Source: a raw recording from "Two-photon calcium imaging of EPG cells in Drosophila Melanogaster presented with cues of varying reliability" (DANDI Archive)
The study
The authors ask how the reliability of cues shapes the head-direction signal in Drosophila, and how cues are combined and learned. Head-fixed flies walk on an air-supported ball with a bright stripe on a 360-degree LED panorama and/or wind as direction cues.

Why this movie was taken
It is one of many recordings across flies and cue conditions; this clip was not chosen for its content. An adult female (60D05/GCaMP7f) has the stripe as its only cue, in closed loop (it moves with the fly's own turns), after a block pairing stripe and wind. GCaMP7f in EPG compass neurons brightens with calcium. The protocerebral bridge runs across the frame; each half maps the full circle of directions. Top: fluorescence, mean of 12 planes, so depth is lost. Bottom: same view, rise above each pixel's 20th percentile in the clip, more smoothed; leftover brain movement also shows. 183 frames, 0 to 59.51 s, about 0.33 s apart, each averaging 3 volumes; rigid in-plane motion correction; fixed contrast; no bleaching correction; orientation may be rotated or mirrored; scale not recorded. Recorded cumulative heading (360 degrees = one turn): 0 at 0 s, -334 at 15 s, -726 at 30 s, -1223 at 45 s, -1435 at 58.5 s.

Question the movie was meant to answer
Where along the bridge is calcium high, and does this pattern change, and how, as the fly turns?

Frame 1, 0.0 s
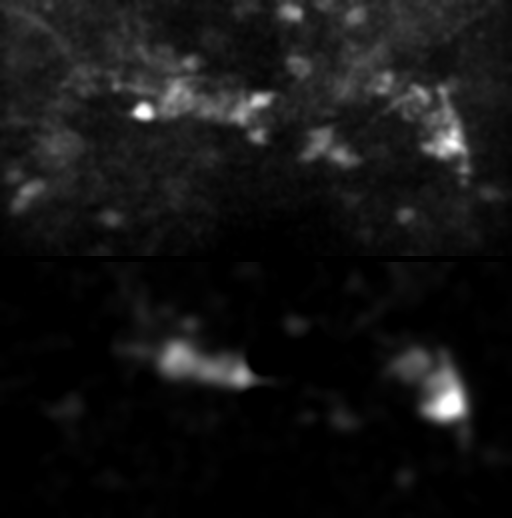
The EPG neurons are holding one head direction, written twice across the protocerebral bridge. Other work shows that each EPG neuron has its dendrites in one wedge of the ellipsoid body and sends an axon to one bridge glomerulus, with neighbouring wedges alternating between the two halves [PMC9477501]. Recurrent excitation and broad inhibition sustain a single activity bump in the ring, which therefore appears once in each half. Turning signals from PEN neurons shift the bump, while inhibitory visual ring-neuron inputs, whose synapses are plastic, tie it to the stripe [PMC12724720]. As the fly makes about four net turns, the experiment tests whether the bump follows heading with only the stripe as cue, after that stripe was paired with wind.

GCaMP7f now reports high calcium at the outer end of one half, with a weaker shoulder toward the midline, and a dimmer, broader band in the middle-to-inner part of the other half. That outer-with-inner pairing is expected, because both halves map direction in the same sense across the bridge, rather than as mirror images. Two intense round spots, one beneath the dimmer band and one at its midline end, do not rise above baseline here, so they are not part of the bump at this moment; they are probably cell bodies or bright neurites. One frame cannot show whether the bump is moving.

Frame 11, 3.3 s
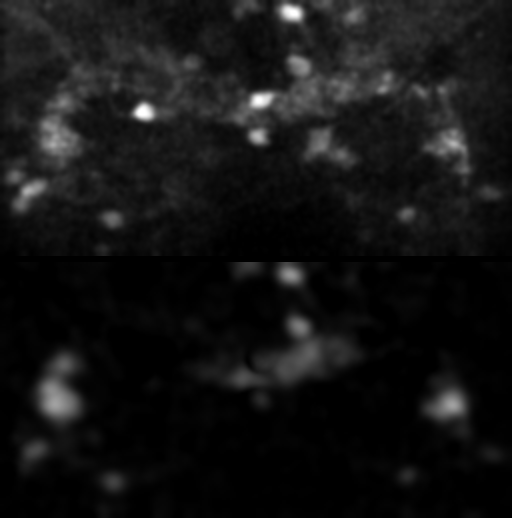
The EPG bump is travelling around the ring, and both of its copies shift in the same direction along the bridge. In the half where the middle-to-inner band was active, its middle part fades first, calcium lingers near the midline, and the outer end switches on. In the other half, the shoulder inside the outer end fades, then the outer end dims as the inner-to-middle glomeruli light up. Activity leaving one end and reappearing at the other is what a circular map laid out in a line should do, so this is probably continuous movement, not a jump.

The movement is uneven. The new outer activity rises mostly by 1.6 s, the whole bump steps back by roughly half a glomerulus at 2.3-2.6 s, and it then spreads forward again. The fly turns about 99 degrees in the first 1.5 s but only 39 degrees in the next, so slower turning fits the slowing; the recorded heading shows no turn back to match the step back. PEN input probably drives the shift, with the moving stripe helping. Several round spots outside the bridge brighten too, probably cell bodies of newly recruited EPG neurons.

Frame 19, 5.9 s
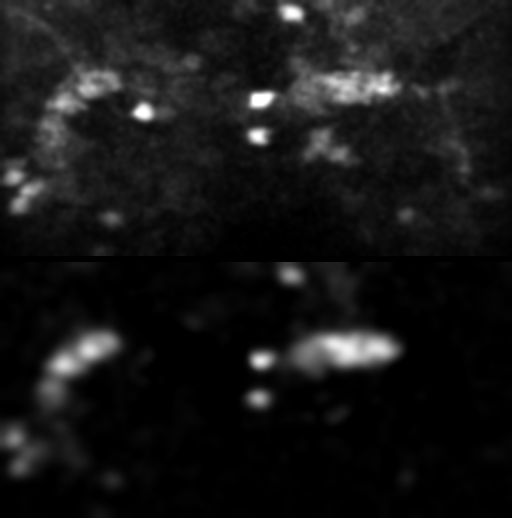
The EPG bump has continued around the ring in the same direction, and it now sits away from the ends of the linear map, leaving one clear copy per half. The trailing activity goes first: calcium on the midline side of one half and at the outer end of the other persists at 3.6 s, then falls sharply by 4.3 s and is almost gone by 4.6 s. The leading glomeruli then brighten stepwise, as one copy moves inward from its outer end and the other moves from inner toward middle glomeruli. This matched sliding strengthens the case for continuous movement of one bump. It covers roughly 85-95 degrees while the fly turns about 50, so the bump regains ground that it had lost while both ends of each half were active.

Both copies also become more intense. The fly is turning at only about 17-20 degrees per second, slightly slower than before, so faster turning does not explain this. Differences in GCaMP7f expression or EPG output between glomeruli, or stronger stripe drive at this position, remain possible. Two round spots at the midline brighten, including the intense one that was quiet at the start, while another just outside the bridge fades; they are probably EPG cell bodies or neurites joining and leaving the active group.

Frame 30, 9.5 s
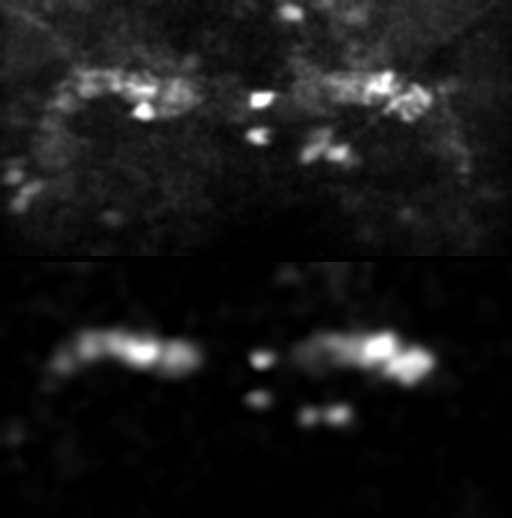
The EPG bump makes net progress in its earlier direction, but now by stepping back and forth. Both copies retreat slightly by 6.5-6.9 s, recover by 7.2 s, and then advance quickly by 7.8 s: one recruits glomeruli toward the midline, the other recruits a glomerulus farther out. By 8.8 s they have slipped back, with the leading glomeruli dimming and the trailing ones brightening, before advancing again by 9.5 s. Because the distant halves reverse together, this is probably one bump moving around the ring, not local flicker or simple GCaMP7f decay, which could not brighten the trailing side.

The second retreat, of about 40 degrees, coincides with a real counterturn: the fly turns back 22 degrees between 7.5 and 9.0 s, so PEN input from the other side probably pushes the bump back. The first retreat has no such match, because heading goes forward 49 degrees between 6.0 and 7.5 s. It may be wobble in the ring network, or a turn too brief for heading recorded every 1.5 s. A pair of round spots beneath the outward-moving copy brightens as the outlying group fades, consistent with EPG cell bodies changing over with the bump.

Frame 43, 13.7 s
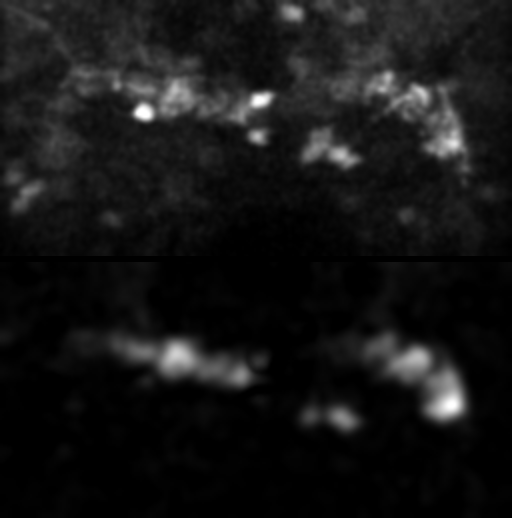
The EPG bump has nearly completed a lap of the ring, again with reversals along the way. By 11.1 s both copies slip back about a glomerulus; by 11.8 s they have advanced past their earlier position, one toward the midline and the other toward the outer end. They hold, partly re-light trailing glomeruli at 13.1 s, then move quickly by 13.7 s, when the outer end of one half fires strongly and the innermost glomeruli of the other half brighten. This resembles the outer-with-inner pairing at the start.

The fly itself has turned only about 280 degrees, and just 60 since 9.5 s, while the bump has gained about 80. The bump therefore now leads heading by roughly a glomerulus, relative to the starting offset. Recorded heading stands still from 9.0 to 10.5 s and then goes forward, so neither reversal has a recorded counterturn behind it. They may be network wobble, or small turns hidden between heading samples. Dimmer activity behind the outer end may be residual GCaMP7f calcium signal. The two midline spots lose their rise as the bump leaves, supporting their link to the previously active EPG neurons.

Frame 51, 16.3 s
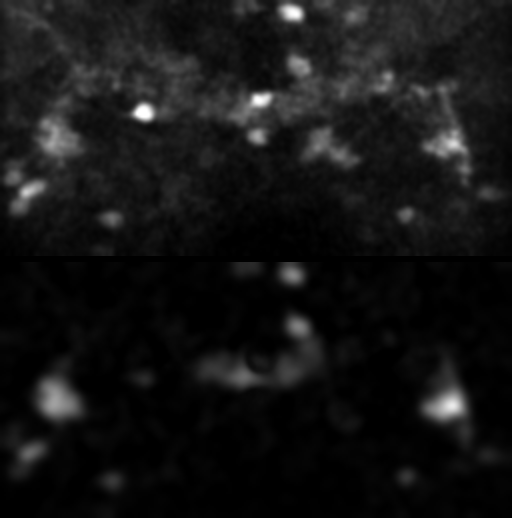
The EPG bump crosses the seam of the linear map and begins a second lap in the same direction, this time without a clear reversal. In one half, the middle glomeruli fade from 14.1 s while the outer end switches on by 14.7 s and strengthens through 16.3 s. In the other half, activity first narrows to the outer end, which stays strong, and the innermost glomeruli rise from about 15.4 s. Each half is therefore active at both ends, probably one bump straddling wedges that are neighbours in the ring, rather than two competing bumps.

At 15 s heading is 26 degrees short of a full turn, yet the bump is already slightly past its starting position, so it leads by about one glomerulus. Bump and fly move at similar speeds here, about 100 and 90 degrees in 2.6 s, which fits steady turning and PEN drive; slow GCaMP7f decay may prolong the trailing side slightly. Spots near the midline and new outer end brighten while the pair below the bridge fades, consistent with a changeover of EPG cell bodies.

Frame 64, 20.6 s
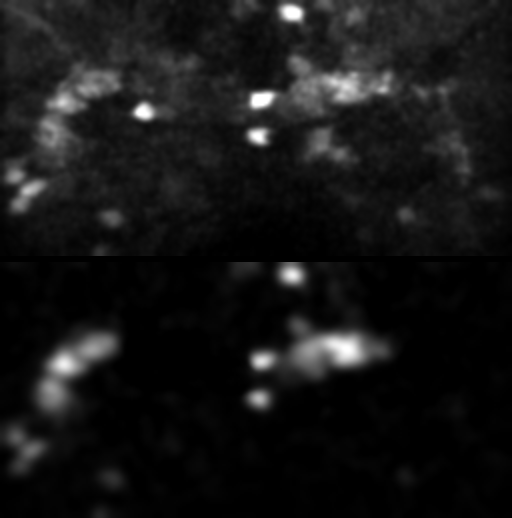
The EPG bump stalls at the seam of the linear map for about 3 s although the fly keeps turning, then moves on quickly in its earlier direction. Until 19.3 s both halves stay active at both ends, with small wobbles, including a step back of roughly half a glomerulus between 18.0 and 19.0 s. By 19.9 s the trailing activity collapses, at the outer end of one half and innermost in the other. By 20.6 s one copy has spread inward from its outer end and the other from inner to middle glomeruli.

The fly turns about 115 degrees during the stall, at nearly 40 degrees per second, so the pause is not a pause in walking. The bump goes from leading heading by over a glomerulus to trailing it by about one, then advances about 80 degrees during some 45 degrees of turning. Something must oppose PEN drive at this stripe position, perhaps ring-neuron input that favours the seam wedges until the stripe moves on. The exit comes about 140-150 degrees past a whole turn, close to the 163 degrees of the first exit at 4.3 s, as expected if the stripe releases the bump. The sudden loss of trailing signal shows that the hold was ongoing EPG activity, not slow GCaMP7f decay.

Both copies brighten and the two midline spots light up, as near 5.9 s, although turning is no faster. This suggests direction-tuned EPG cell bodies or neurites, and brightness that depends on ring position.

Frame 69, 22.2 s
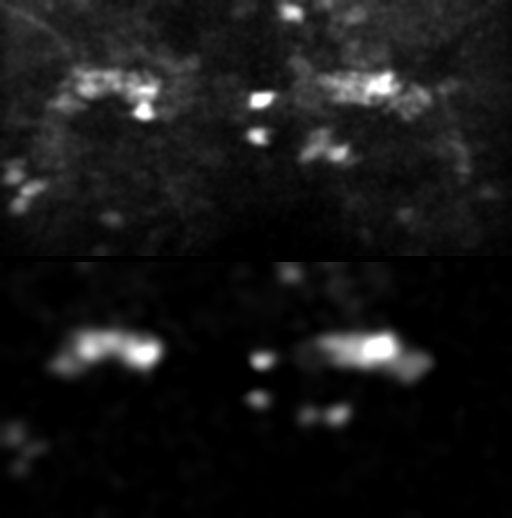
The EPG bump keeps moving around the ring in its earlier direction, now without a visible reversal. Each half takes on glomeruli at its leading edge while dropping them behind. One copy adds an inner glomerulus, faint at 21.6 s and strong by 21.9 s, as its outermost group fades. The other first strengthens its outer side, then adds a dimmer glomerulus farther out at 21.9 s as its innermost part declines.

The bump therefore shifts without growing much wider, as expected if PEN input excites the next wedges while broad inhibition silences those behind. Each copy moves by about one and a half glomeruli, roughly 60-70 degrees on the known map, while the fly turns only about 35 degrees. The bump is thus faster than the fly here and makes up the ground it lost at the seam, probably because the stripe pulls in the same direction as PEN input.

The pair of spots beneath the outward-moving copy lights up, as at 9.5 s, while those beside the other half's outer end fade. This repeat supports their being direction-tuned EPG cell bodies.

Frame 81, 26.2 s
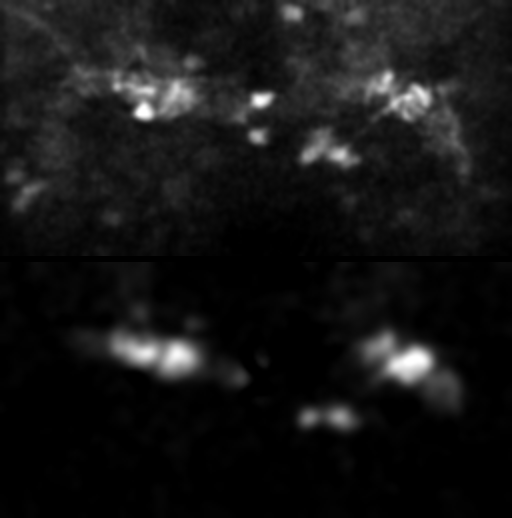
The EPG bump steps back, recovers and then advances, ending farther along in its earlier direction. At 22.9 s both copies retreat by about a glomerulus: one re-lights its outer end while the other spreads toward the midline and loses its outermost glomerulus. By 23.5 s they are almost back where they were, and by 24.2 s both have jumped ahead. After that the advance is slow, as trailing glomeruli fade and faint activity appears ahead, near the midline in one half and at the outer flank of the other by 26.2 s.

The retreat has no recorded counterturn, because heading goes forward 44 degrees between 22.5 and 24.0 s; network wobble or a very brief turn could produce it. The slow phase does match the fly, which nearly stops from 24 s and even turns back 9 degrees by 25.5 s. The bump still creeps forward by 30-40 degrees in that time, so by 26.2 s it leads heading by about a glomerulus again.

As the outer glomerulus becomes strongly active, a thin process appears between it and the pair of spots beneath. It is probably a neurite of the same EPG neurons, which strengthens the reading of those spots as cell bodies. The midline spots lose their rise again, as on the first lap.

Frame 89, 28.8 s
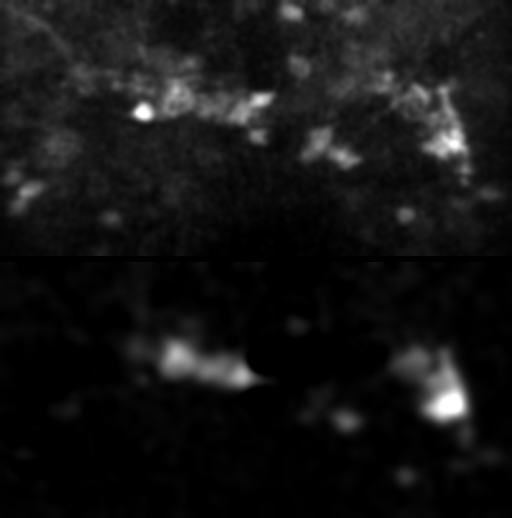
The EPG bump moves steadily onward, without a visible reversal, and nears the end of its second lap. In one half, the broad outer flank lights first, by 26.5-27.1 s; its outermost part then dominates from 27.8 s while the trailing glomerulus fades. In the other half, activity drains from the middle glomeruli as those nearest the midline brighten. Neighbouring glomeruli trade activity gradually, so the bump can probably represent directions between wedges. Most of the handover is done by 28.4 s, after which it nearly stops.

The arrangement closely matches that of the first frame, two laps earlier, and heading is now about 697 degrees, 23 short of two turns. Bump and heading agree to within about half a glomerulus. The fly turns some 80 degrees in this interval while the bump covers about 60, so the lead it held at 26.2 s shrinks.

In the pair of spots beneath the bridge, one loses its rise sooner than the other, so they are probably EPG cells with slightly different preferred directions. A separate spot brightens below the outer end, probably another recruited cell body.

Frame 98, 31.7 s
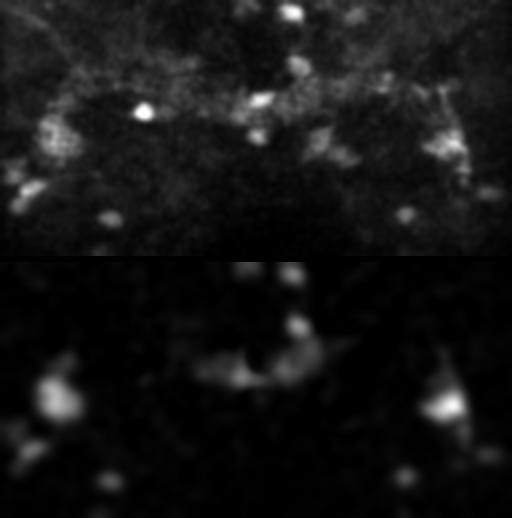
The EPG bump crosses the seam of the linear map again and starts a third lap, after a small step back at 29.1-29.4 s, when both halves briefly strengthen their trailing glomeruli. One half then switches on its outer end, first clearly at 29.8 s and strongly by 30.7 s, while its middle glomeruli fade. The other half narrows to its outer end, and its innermost glomeruli rise more weakly from about 30.7 s. By 31.4 s the advance slows, with both ends of each half still active, as at the first seam crossing.

At 30 s heading is only 6 degrees past two full turns, and the bump is close to its starting arrangement, just entering the seam. Over whole turns the error therefore does not accumulate, to within roughly a glomerulus, as expected if the stripe anchors the bump. Within each turn the offset is not constant: the bump has run ahead of the fly and fallen behind it by about a glomerulus.

The remaining spot of the pair beneath the bridge fades, while those near the midline and new outer end brighten, repeating the earlier changeover of probable EPG cell bodies.

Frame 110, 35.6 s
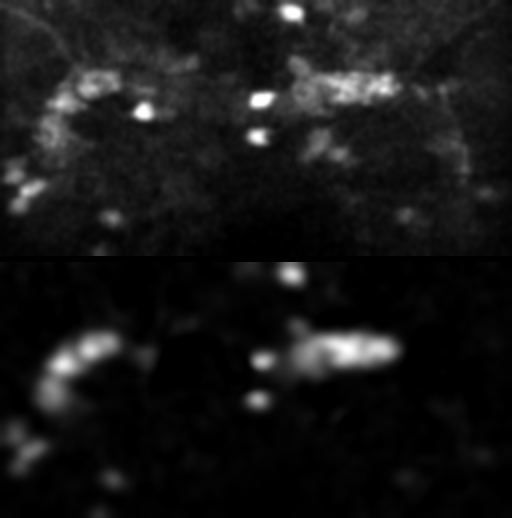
The EPG bump stalls at the seam of the linear map for about 2.5 s while the fly keeps turning, then leaves quickly in its earlier direction. Both ends of each half stay active through 33.7 s, but most of this activity weakens, more clearly on the leading side. By 34.3 s the leading glomeruli recover. By 35.0 s the trailing outer end has nearly gone silent, and by 35.6 s one copy spreads inward from its outer end while the other fills inner to middle glomeruli, both much brighter.

The fly turns about 115 degrees during the stall, the same amount as in the stall one lap ago, and again leaves the bump about a glomerulus or more behind. The bump then advances some 85-90 degrees during only 50 degrees of turning. It exits when heading is roughly 155-165 degrees past a whole turn, close to the two earlier exits, so the release depends on stripe position rather than on when the fly speeds up. Ring-neuron input probably holds the seam wedges against PEN drive until the stripe has moved far enough. In other work bump amplitude rises with turning speed [PMC5440168], but here the bump is dimmest during fast turning, so position or conflict between the two inputs is the likelier cause.

The two midline spots light up for a third lap, strengthening their reading as direction-tuned EPG cell bodies or neurites.

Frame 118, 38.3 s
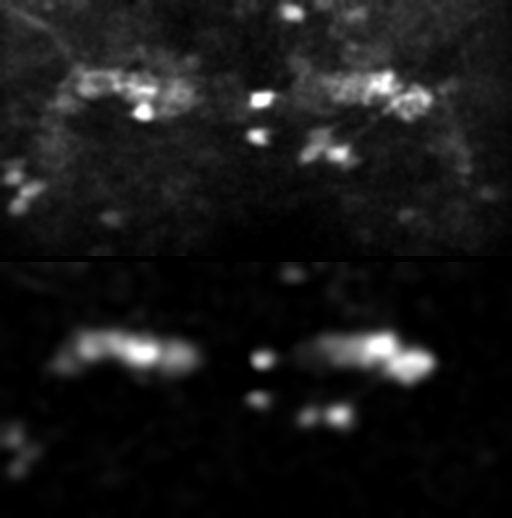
The EPG bump moves on in its earlier direction in two pushes separated by a small retreat. By 36.6 s one copy extends toward the midline and the other faintly recruits an outer glomerulus. Both leading edges withdraw by 36.9-37.3 s, then return by 37.9 s, and by 38.3 s that outer glomerulus fires strongly while the trailing glomeruli, at the outer end of one half and innermost in the other, lose most of their rise. The matched retreat again points to the whole bump stepping back. It falls in a pause, because heading is the same at 36.0 and 37.5 s; a small counterturn inside that pause is possible. The fly then turns about 20 degrees as PEN drive resumes, while the bump goes forward by about a glomerulus in 1 s.

The pair of spots beneath the bridge lights up for a third lap, with the thin process reappearing. These probable cell bodies keep their rise during the retreat, when the outer glomerulus loses its own, perhaps because somatic calcium clears more slowly or because some belong to EPG neurons of the neighbouring, still active glomerulus.

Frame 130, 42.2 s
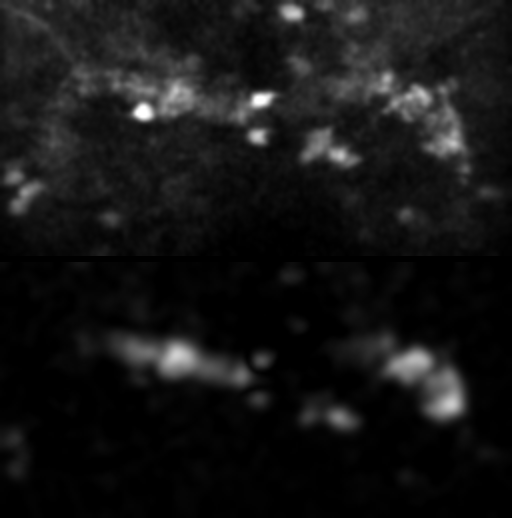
The EPG bump loses ground and then regains it, ending farther along its third lap, while the fly turns steadily onward. A push forward by 39.6 s faintly recruits the outer flank of one half and the innermost part of the other, but both copies then slide back through 40.9 s, re-lighting trailing glomeruli toward the midline in one half and at the outer end of the other. By 42.2 s that trailing activity has collapsed and the two leading outer glomeruli dominate one half, while the other half peaks nearer the midline.

Heading shows no counterturn: it goes forward about 45 degrees during the slide back and 110 degrees between 39.6 and 42.2 s. The centre of activity moves back roughly two glomeruli and returns, so by 42.2 s the bump lags the fly by 60-80 degrees, a true slip rather than a turn. During it both copies become broad and fall to about half their peak brightness. Slow turning cannot be the reason, because the fly is turning at 25-55 degrees per second. Probably PEN drive and stripe input disagree and neither wins cleanly, although rapid back-and-forth movement blurred by GCaMP7f decay and frame averaging would look similar.

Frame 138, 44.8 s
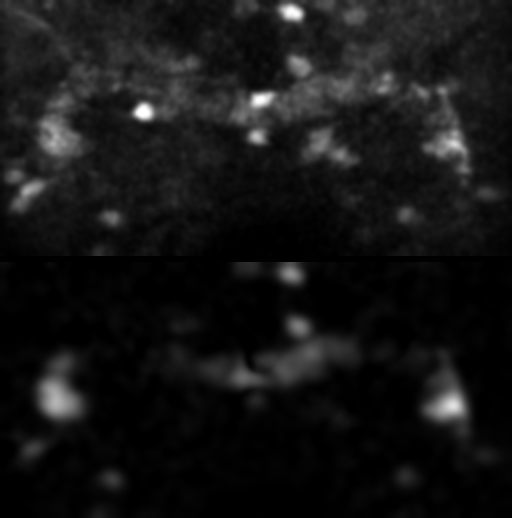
The EPG bump reaches the seam of the linear map a third time, first well behind the fly and then catching up. At 42.8 s both copies briefly become broad and dim again and trailing glomeruli re-light. One half then narrows to its outer end and, by 44.8 s, lights its innermost glomeruli. In the other half, activity drains toward the midline while the outer end switches on, faintly from 43.2 s and strongly by 44.8 s.

At 44.1 s the pattern is almost the same as at 15 s, when heading was 26 degrees short of a turn, but heading is now about 100 degrees past three turns. The bump is therefore roughly two glomeruli late, the lag left by its slip near 40-41 s. Between 44.1 and 44.8 s it moves about 55-70 degrees while the fly turns about 30. The pattern at 44.8 s then matches those near 19.3 and 34.3 s, late in the earlier stalls, when heading was at a similar point in its turn, 129-155 degrees against 133 now. Most of the lag relative to the stripe has thus been removed within about a second. Because pure PEN integration would carry the error forward, the stripe probably pulled the bump on.

The pair of probable cell bodies beneath the bridge fades while spots near the midline and new outer end brighten, repeating the earlier changeover.

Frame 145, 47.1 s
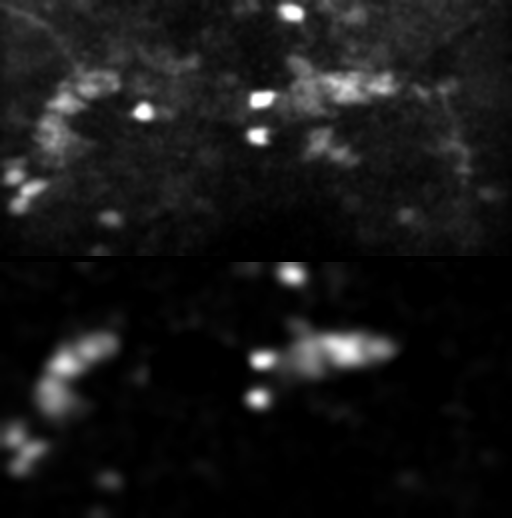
The EPG bump leaves the seam of the linear map and starts its fourth lap, without a visible reversal. The trailing outer end fades most between 44.8 and 45.1 s and is nearly silent by 46.4 s. Meanwhile one copy spreads inward from its outer end, and the other shifts from the innermost toward the middle glomeruli. The leading edges advance by 45.8 s, almost hold from 46.4 to 46.8 s, then advance again by 47.1 s, when both copies are brighter.

The exit comes at roughly 145-150 degrees past three turns, near the same point of the turn as the three earlier exits. The stay at the seam was short because the bump arrived late, not because it left early. This favours release by stripe position over a network that sticks for a fixed time or a fly that pauses at a favourite heading. The bump then moves about 80 degrees while the fly turns 50, and by 47.1 s bump and heading agree again to within about a glomerulus.

The two midline spots light up for a fourth time, about 11 s after the third, against about 15 s for earlier laps, in keeping with the faster turning before this.

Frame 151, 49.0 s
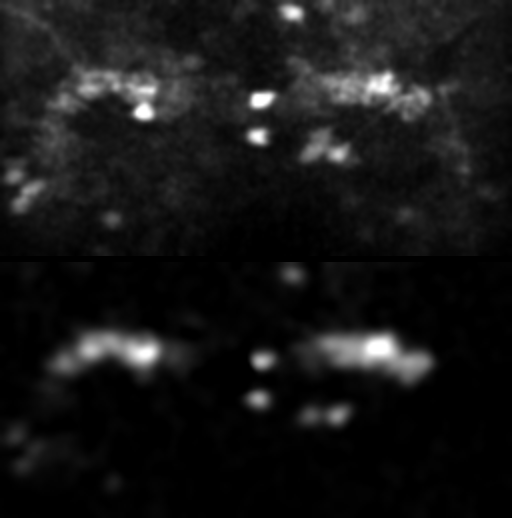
The EPG bump advances about a glomerulus on its fourth lap, slips back briefly and recovers. By 48.1 s one copy has lit an inner glomerulus as its outermost part fades, while the other has recruited a glomerulus farther out and loses its midline side. At 48.4-48.7 s both leading edges dim and trailing glomeruli re-light in at least the first half, before both advance again at 49.0 s. Recorded heading goes steadily forward at about 20-35 degrees per second with no counterturn, so the small retreat is probably slippage or wobble of the bump, unless a turn was too brief to be sampled. Net bump movement is close to that of the fly, about 60 against 55 degrees, so after the catch-up the two travel together.

The pair of probable cell bodies beneath the bridge lights up for a fourth time. It stays bright through the retreat, and the spots beside the opposite outer end do not rebound. Slower somatic calcium would explain this, but so would cell bodies that belong to the neighbouring, still active glomerulus.

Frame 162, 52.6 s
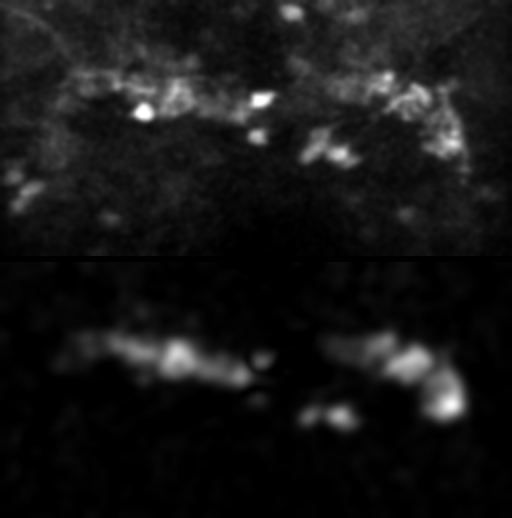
The EPG bump rocks forward and back before leaping ahead, ending near the close of its fourth lap. Both copies advance by 49.7 s, fall back by 50.4 s and advance again by 51.0-51.3 s, when the outer flank of one half glows faintly. They slip back and partly re-light trailing glomeruli at 51.7-52.0 s. By 52.6 s that outer flank fires strongly and the innermost glomeruli of the other half join in. The fly turns slowly and only forward in the recorded heading, about 75 degrees in 3.6 s, whereas the bump swings back by 30-35 degrees twice. Wobble in the ring network is therefore at least as likely as counterturns too brief to be sampled.

One of the paired spots beneath the bridge is brightest around 50.4-51.0 s, even as the outer glomerulus dims at 50.4 s, fitting slower somatic calcium or tuning to a slightly different direction. The midline spots fade as the bump leaves.

Over the interval the bump gains about 90 degrees against the fly's 75, so it stays within a glomerulus of its starting offset from heading.

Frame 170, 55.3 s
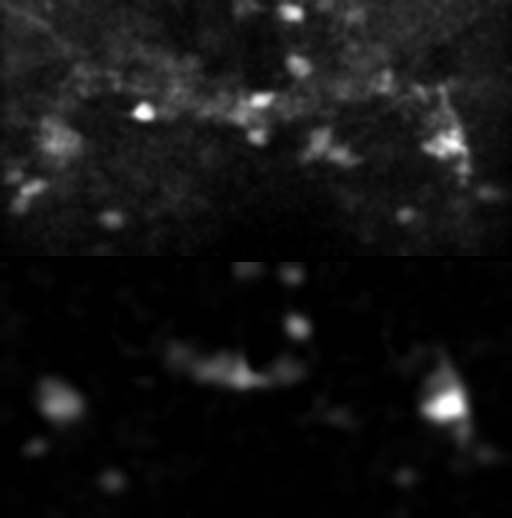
The EPG bump moves into the seam of the linear map a fourth time, in its usual direction and without a clear reversal. It nearly holds from 53.0 to 53.6 s. Activity in one half then collapses onto the outer end, and its innermost glomeruli rise weakly from about 54.9 s. The other half drains toward the midline while its outer end appears at 54.0 s and strengthens through 55.3 s.

Heading at 55.3 s is about 1439 degrees, almost exactly four turns, and the bump is just past its starting position, ahead of the fly by up to a glomerulus. The pattern resembles those near 15.7 and 30.4-31.1 s, when the fly was close to completing a turn or had just done so. The bump has thus returned to its usual relation to the stripe, and the slip of the third lap has left no lasting error.

The paired spots beneath the bridge fade as those near the midline and below both outer ends brighten, the same changeover of probable EPG cell bodies. A midline spot rises from 53.0 s, before the new outer end, so it probably belongs to EPG neurons with a slightly different preferred direction.

